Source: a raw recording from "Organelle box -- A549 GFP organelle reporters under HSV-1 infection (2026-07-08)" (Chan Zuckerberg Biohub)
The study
Live A549 human lung adenocarcinoma cells, each well carrying one GFP organelle marker (SEC61B, TOMM20, TOMM70, PEX3 or ATP1B3), are filmed uninfected or with mCherry-tagged herpes simplex virus 1 (HSV-1) at MOI 3.

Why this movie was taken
It is one field of many in a collection pairing organelle reporters with label-free, virus and nuclear channels; it was not chosen for what it shows. With this marker there are 32 infected fields (wells B1, C1) and 18 uninfected fields (A1, D1). Top left: GFP-SEC61B, endoplasmic reticulum, maximum projection that may not span the whole cell depth. Top right: phase reconstructed from brightfield, one plane. Bottom left: viral mCherry, which fills infected cells, one plane. Bottom right: Hoechst (DNA), one plane. Spinning-disk confocal, 0.351 µm per pixel; 7 frames at 0, 3, 6, 9, 12, 15 and 18 h after virus addition. Cells can move, divide or detach unseen between frames. Fluorescence is reduced in size, at fixed contrast and gamma 0.7; the brightest parts can saturate. Bleaching, drift and focus are uncorrected.

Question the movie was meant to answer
Over 18 h after HSV-1 is added, do the ER reporter, cell shape, viral mCherry and nuclear DNA stain change, and if so when and in which cells?

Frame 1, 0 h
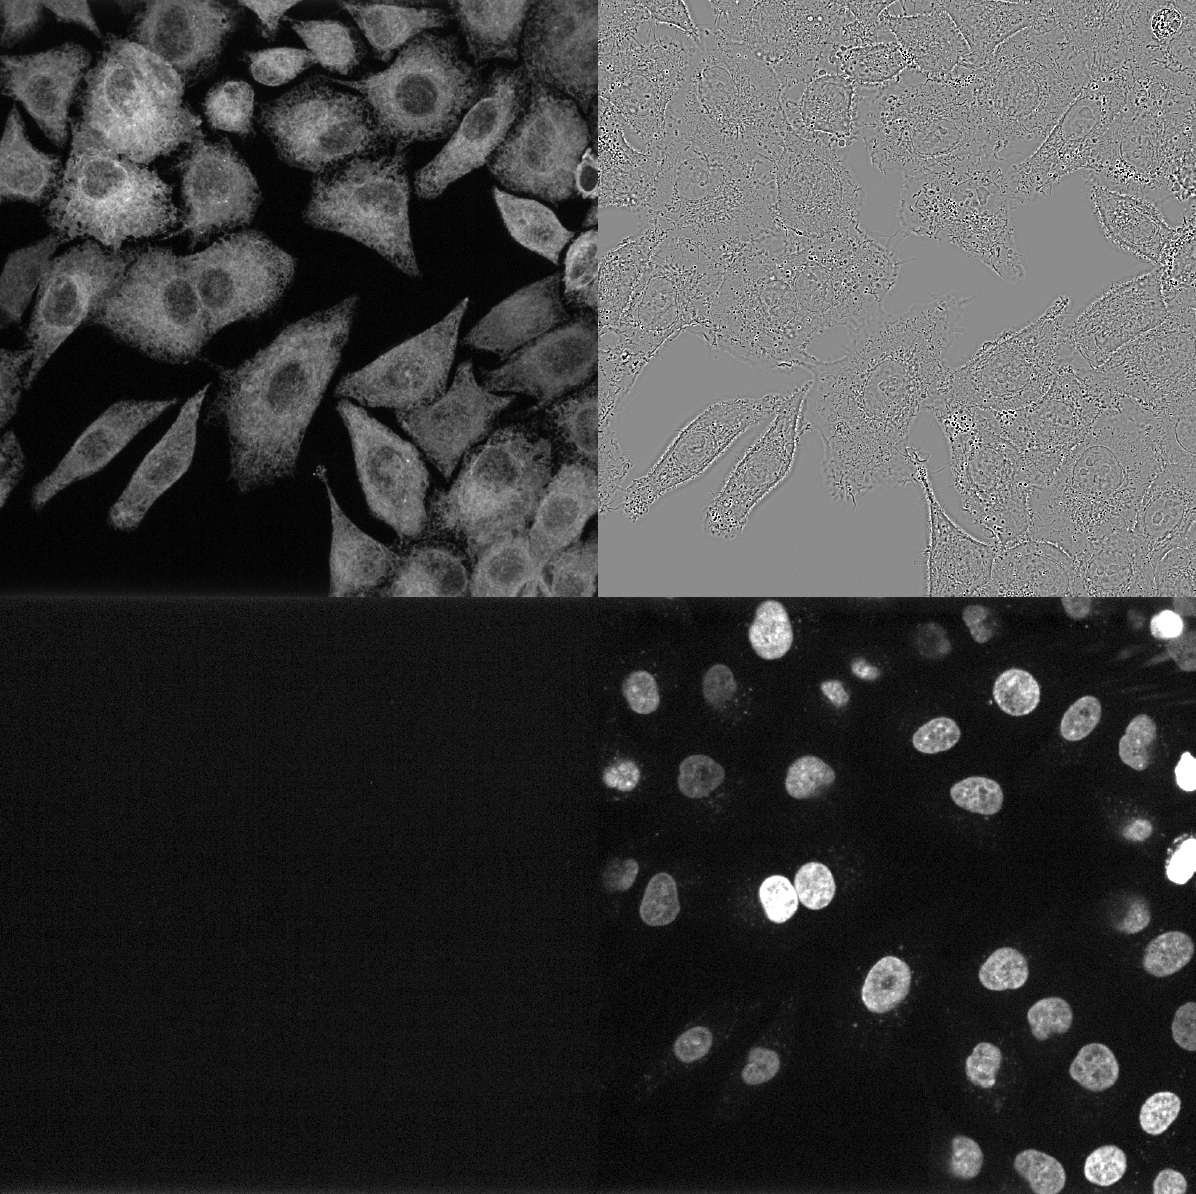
These A549 lung epithelial cells have only just met HSV-1, and they still look like an uninfected, subconfluent sheet: no viral mCherry rises above background, as expected before viral genes have had time to be expressed. SEC61B, a subunit of the translocon that passes new proteins into the ER, marks a continuous membrane system. It is dense around each nucleus, traces the nuclear envelope as a rim and thins to a lacy network at spread cell margins. Reporter level varies between cells, probably through differences in expression and cell thickness.

Most cells are flat and adherent, polygonal where they touch and spindle-shaped beside open ground. Their nuclei are smooth, oval and in interphase, with textured chromatin and dark nucleoli. A few rounded cells at the margin with very bright, compact DNA are probably dying or dividing, so they form a pre-existing background of abnormal cells.

From other work, HSV-1 capsids deliver DNA through nuclear pores; the genome replicates in compartments that push host chromatin aside, new capsids leave across the nuclear envelope, and viral glycoproteins are made in the ER. The experiment therefore asks whether mCherry onset in each cell is followed by changes in ER, chromatin and adhesion. At MOI 3, about 95% of cells would be expected to receive infectious virus, though not to progress in step.

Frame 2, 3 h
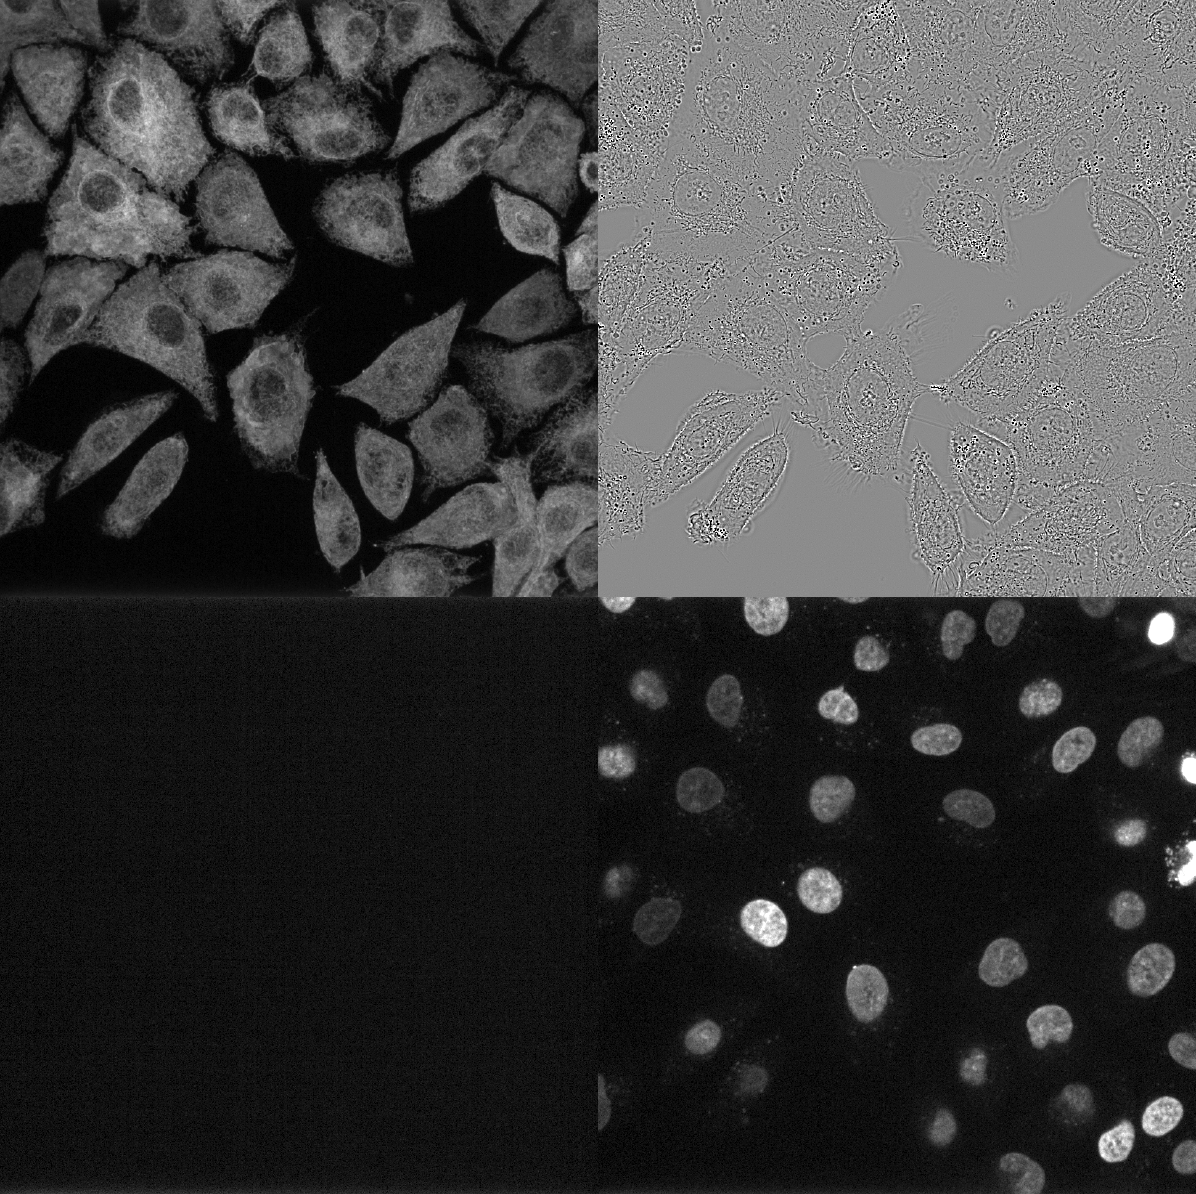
At 3 h the cells are still moving and finishing ordinary cell-cycle business, with no visible commitment to viral production: mCherry remains at background in every cell. Virus may already have entered and begun immediate-early transcription, as known from other work, but this reporter has not accumulated enough to show it.

Two neighbouring small cells with compact nuclei have spread, and their nuclei have enlarged, as expected of daughters re-entering G1 after a division shortly before imaging. Two nuclei that had been touching have moved apart as their cells migrated. The large cell beside the open ground and several of its neighbours have pulled in their margins, and total cell cover stays near 69%. Uninfected fields of this marker gain cover over the same 3 h, so an early response to the inoculum is possible, although motility alone could move single margins.

SEC61B still forms a perinuclear network and nuclear rims. Nuclear stain drops by about a quarter but keeps its interphase texture. Uninfected nuclei fade by about a sixth to a quarter too, so bleaching or dye loss is likelier than viral remodelling. The abnormal compact DNA at the margin, already flanked by specks at 0 h, breaks up further, consistent with pre-existing cell death.

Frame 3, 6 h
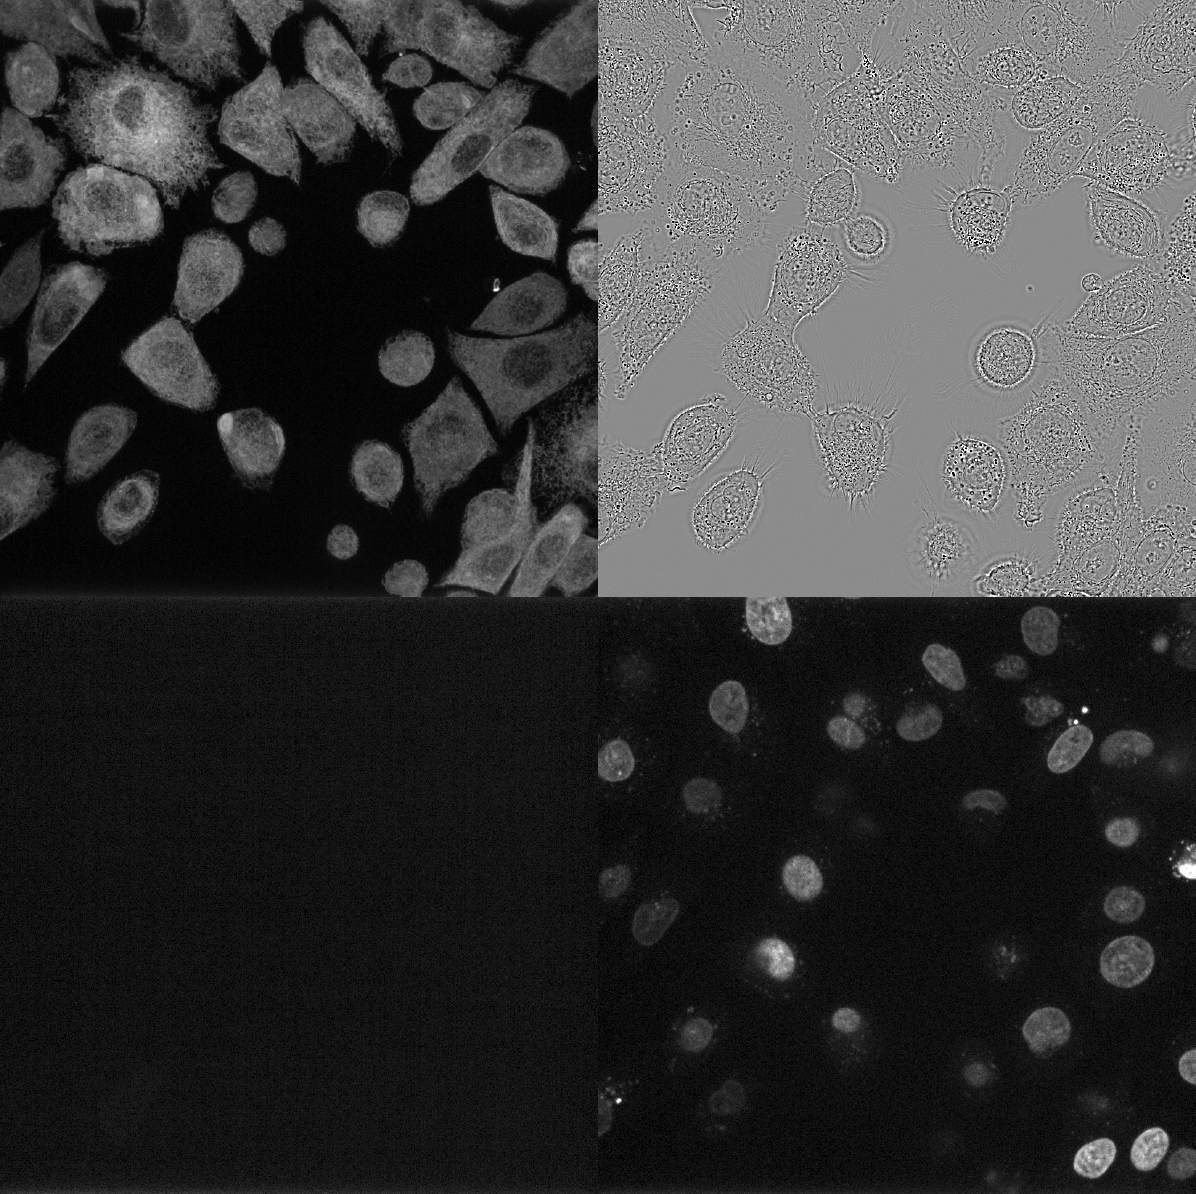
The cells are now losing their spread, adherent form, most clearly around the open ground. Cells that were polygonal or spindle-shaped have pulled in and rounded, leaving thin retraction fibres, while many in the denser sheet stay flat; cell cover falls from about 69% to 55% of the field. Uninfected fields of this marker, filmed at the same times, keep spreading through these hours, so exposure to the viral inoculum, rather than imaging or routine handling, is the likeliest cause. In other work early rounding comes from virus-driven changes in cytoskeleton and adhesion. Almost every rounded cell is still at mCherry background, so rounding mostly precedes detectable reporter. One contracted spindle beside the open ground is the exception, its mCherry just emerging above its surroundings. The 3 h margin retraction may have been the start of this.

As cells contract, SEC61B loses its lacy margins and packs inward. A few cells gather it into bright peripheral patches, probably ER crowding or early reorganisation. In one rounded cell the ER fills one side and a crescent-shaped nucleus the other. Many rounded cells show dim or mottled DNA without mitotic condensation in this plane; lifting out of focus could explain this as readily as viral chromatin remodelling. Two small rounded cells where one stood may be daughters of an unseen division.

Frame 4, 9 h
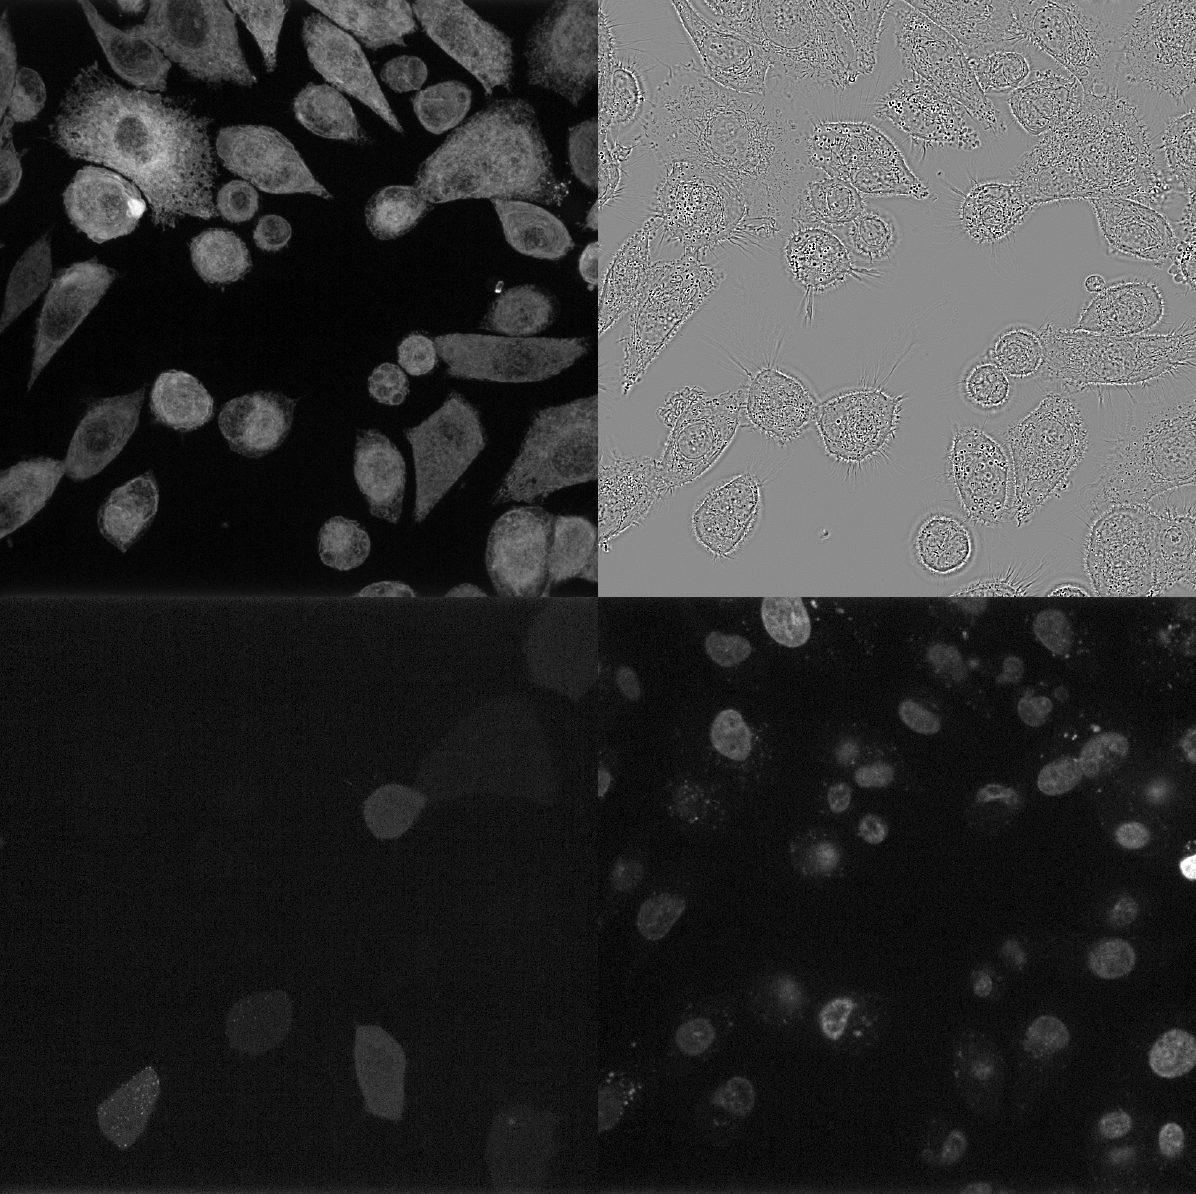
Viral gene expression has now become readily detectable, but only in some cells, about an eighth of the cell-covered area. Weak mCherry fills four rounded or contracted cells clearly and a few others faintly, including the large, still-spread cell touching one of them. Two of the four already hold fine mCherry puncta. Rounding and reporter do not run in lockstep: several round cells, two newly contracted beside the open ground, remain at or very near mCherry background. They may be infected below detection, stressed or dividing.

The rounded cell with the crescent nucleus at 6 h is now mCherry-positive, which strengthens the viral reading of that change. In another positive cell, DNA forms a bright, broken rim around a dark interior, as expected if a viral replication compartment pushes chromatin outward, although a single plane cannot prove it. Its SEC61B has lost its peripheral patches and packs beside the nucleus. Across the field, nuclei present smaller outlines in this plane than at 6 h, as expected when rounding cells lift and narrow them.

SEC61B outlines large voids in a few small round cells without mCherry; these may be swollen vacuoles or lobed nuclei that exclude ER, so voids do not mark visible infection. Two small adjacent cells replace one round cell, possibly after division. One very spread, reporter-negative cell keeps its lacy ER.

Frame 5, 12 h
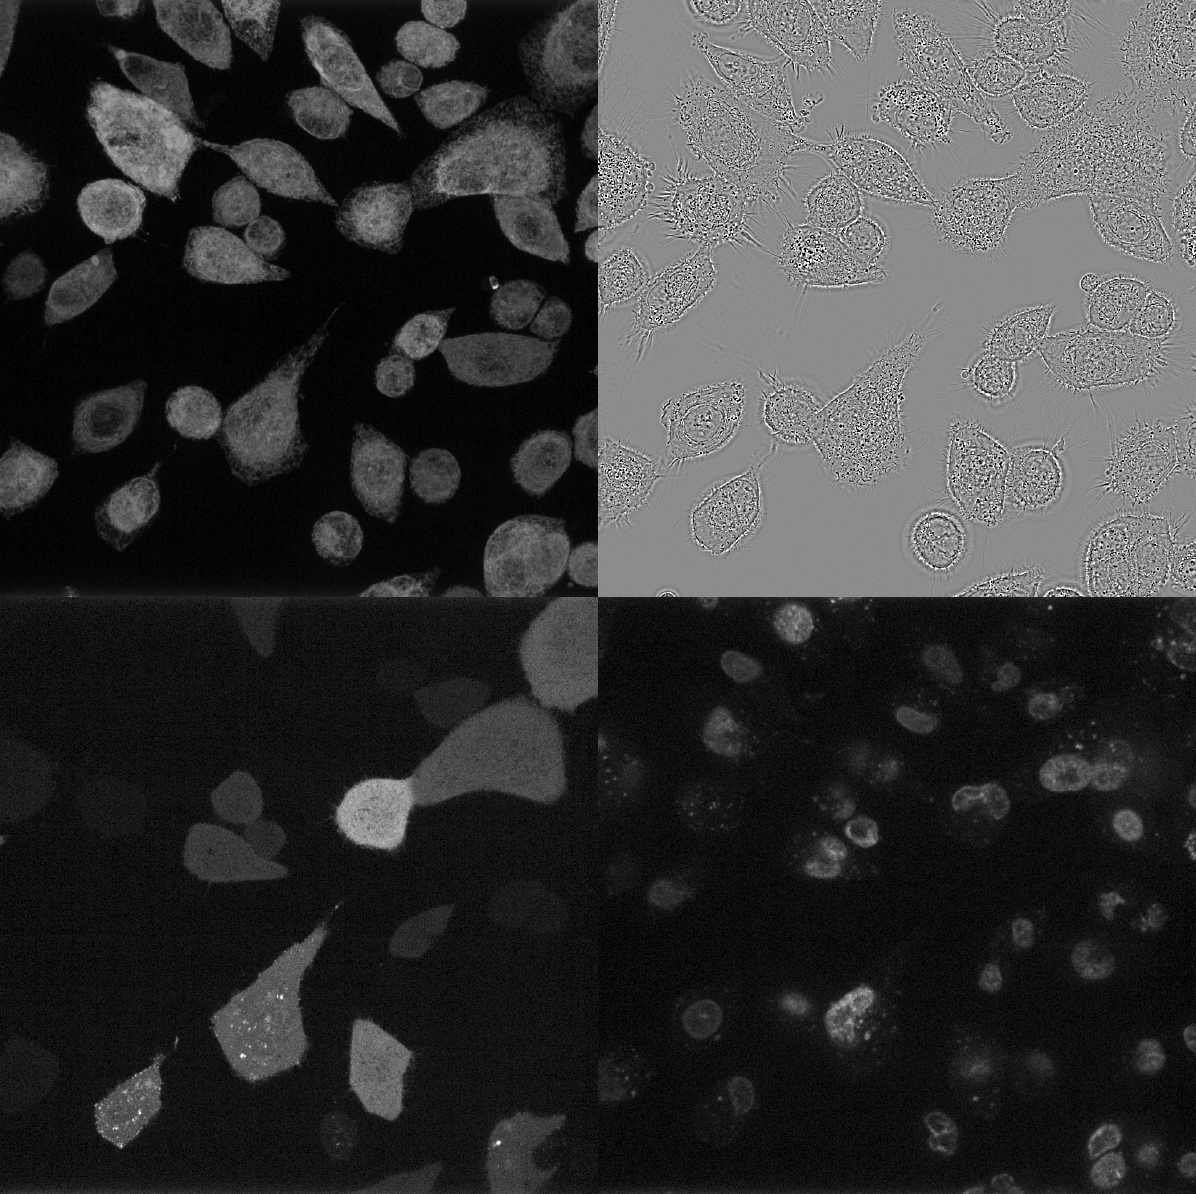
Viral gene expression is now spreading through the field and rising steeply, but still unevenly. The cells positive at 9 h gain mCherry, most strongly the round cell touching the large spread one. Many others cross detection, including a cluster of three, so the positive share of cell area roughly triples to about 39%. Onset differing by more than 3 h between cells is known for synchronised HSV-1 infection [PMC5671993], so asynchronous first-round infection can explain this; secondary spread is also possible. At least four positive cells contain mCherry puncta, more prominent than at 9 h in the two that had them, perhaps aggregates or endolysosomes.

Rounding proves reversible in some cells: the cell with the broken DNA rim at 9 h has re-spread into a polarised cell with a long tail, more than doubling its footprint. The crescent-nucleus cell, now the brightest, and one cell of the cluster have also flattened while gaining reporter. The 6 h rounding was therefore not terminal cytopathic effect. Conversely, a polygonal cell has rounded and the very spread, lacy cell has contracted, both with little or no mCherry, and total cell cover still falls.

SEC61B follows these shape changes, filling the new tail, without a collapse unique to infected cells. Several positive nuclei now show bright DNA rims around dark interiors, while the tailed cell's enlarged nucleus is bright and mottled, strengthening the case for viral replication compartments.

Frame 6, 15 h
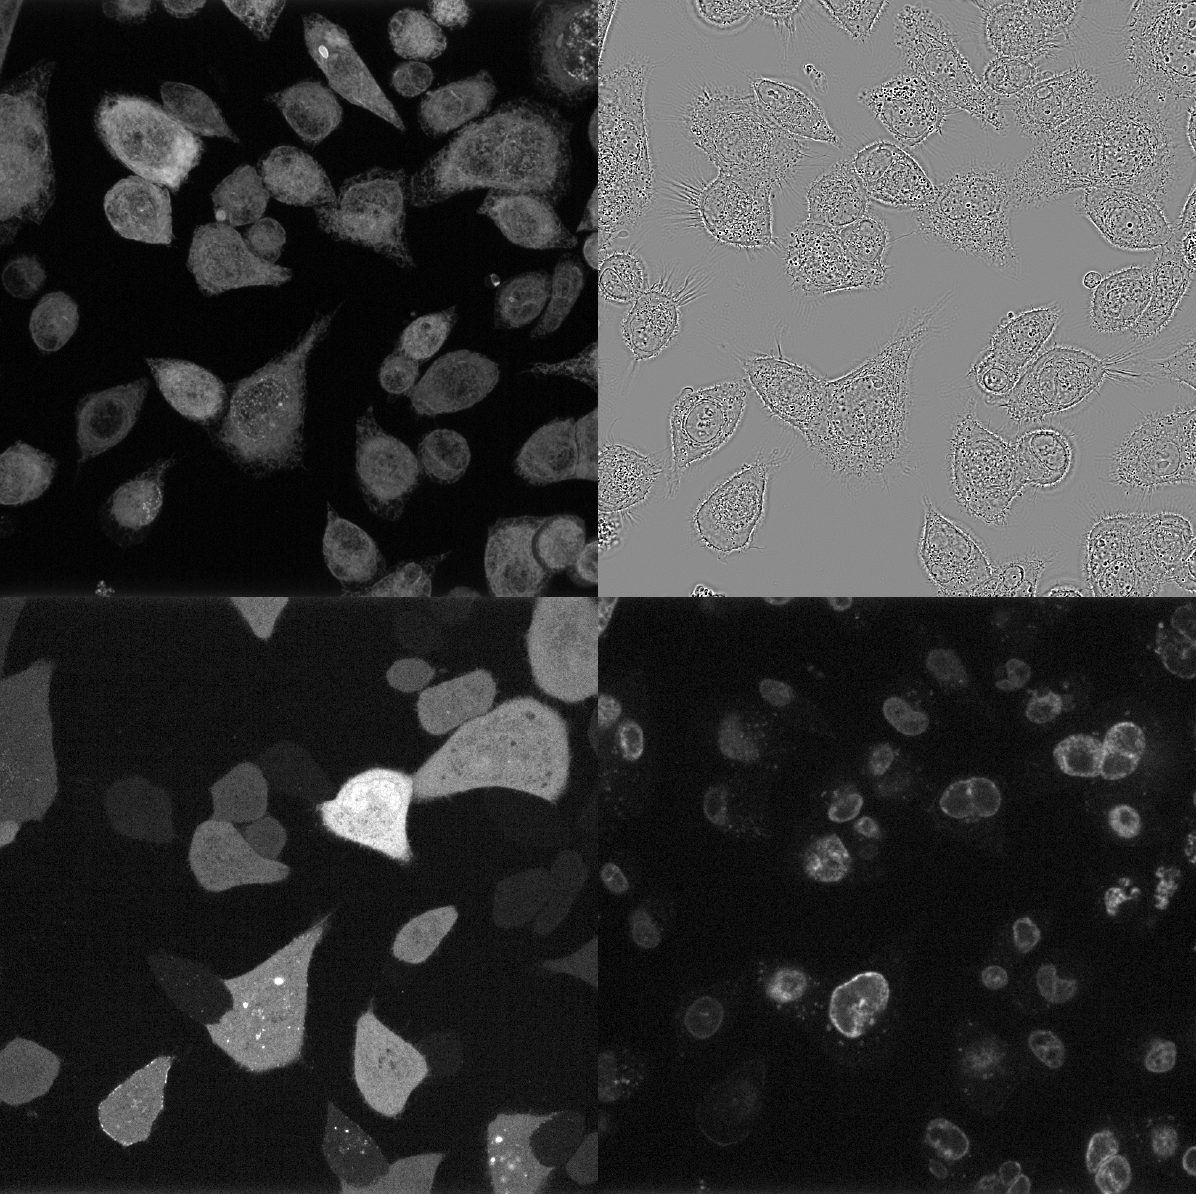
Infected cells are now deep in viral expression and are showing their first distinct ER change. mCherry climbs in most positive cells, most strongly in the brightest cell, where it is concentrated over the nucleus. Two weak cells, one beside the large spread cell and one small spindle, rise about six- to sevenfold. In the cluster of three, the flattened cell roughly doubles while its two rounder neighbours stay dimmer and gain less in absolute terms. Infection therefore differs in pace as well as onset. The large cell gains small mCherry-excluding holes, probably vacuoles or lipid droplets.

In the tailed cell, SEC61B thins over the nucleus and gathers into puncta there and around its rim; similar spots appear in the smaller punctate cell and a large positive cell at the field edge, and fine ones are starting over the large spread cell's paired nuclei. This may reflect nuclear-envelope or ER remodelling during viral egress. In the tailed cell the spots barely coincide with its mCherry puncta, so bleed-through or shared autofluorescence is unlikely. Its DNA rim is now more complete, consistent with expanding replication compartments.

Re-spreading continues in single cells: the round cell beside the tail becomes a spindle and another becomes teardrop-shaped. Total cell cover holds near 41%, so recovery is partial. Two adjacent, weakly positive cells contain bright, clumped DNA, possibly nuclear fragmentation, yet remain attached.

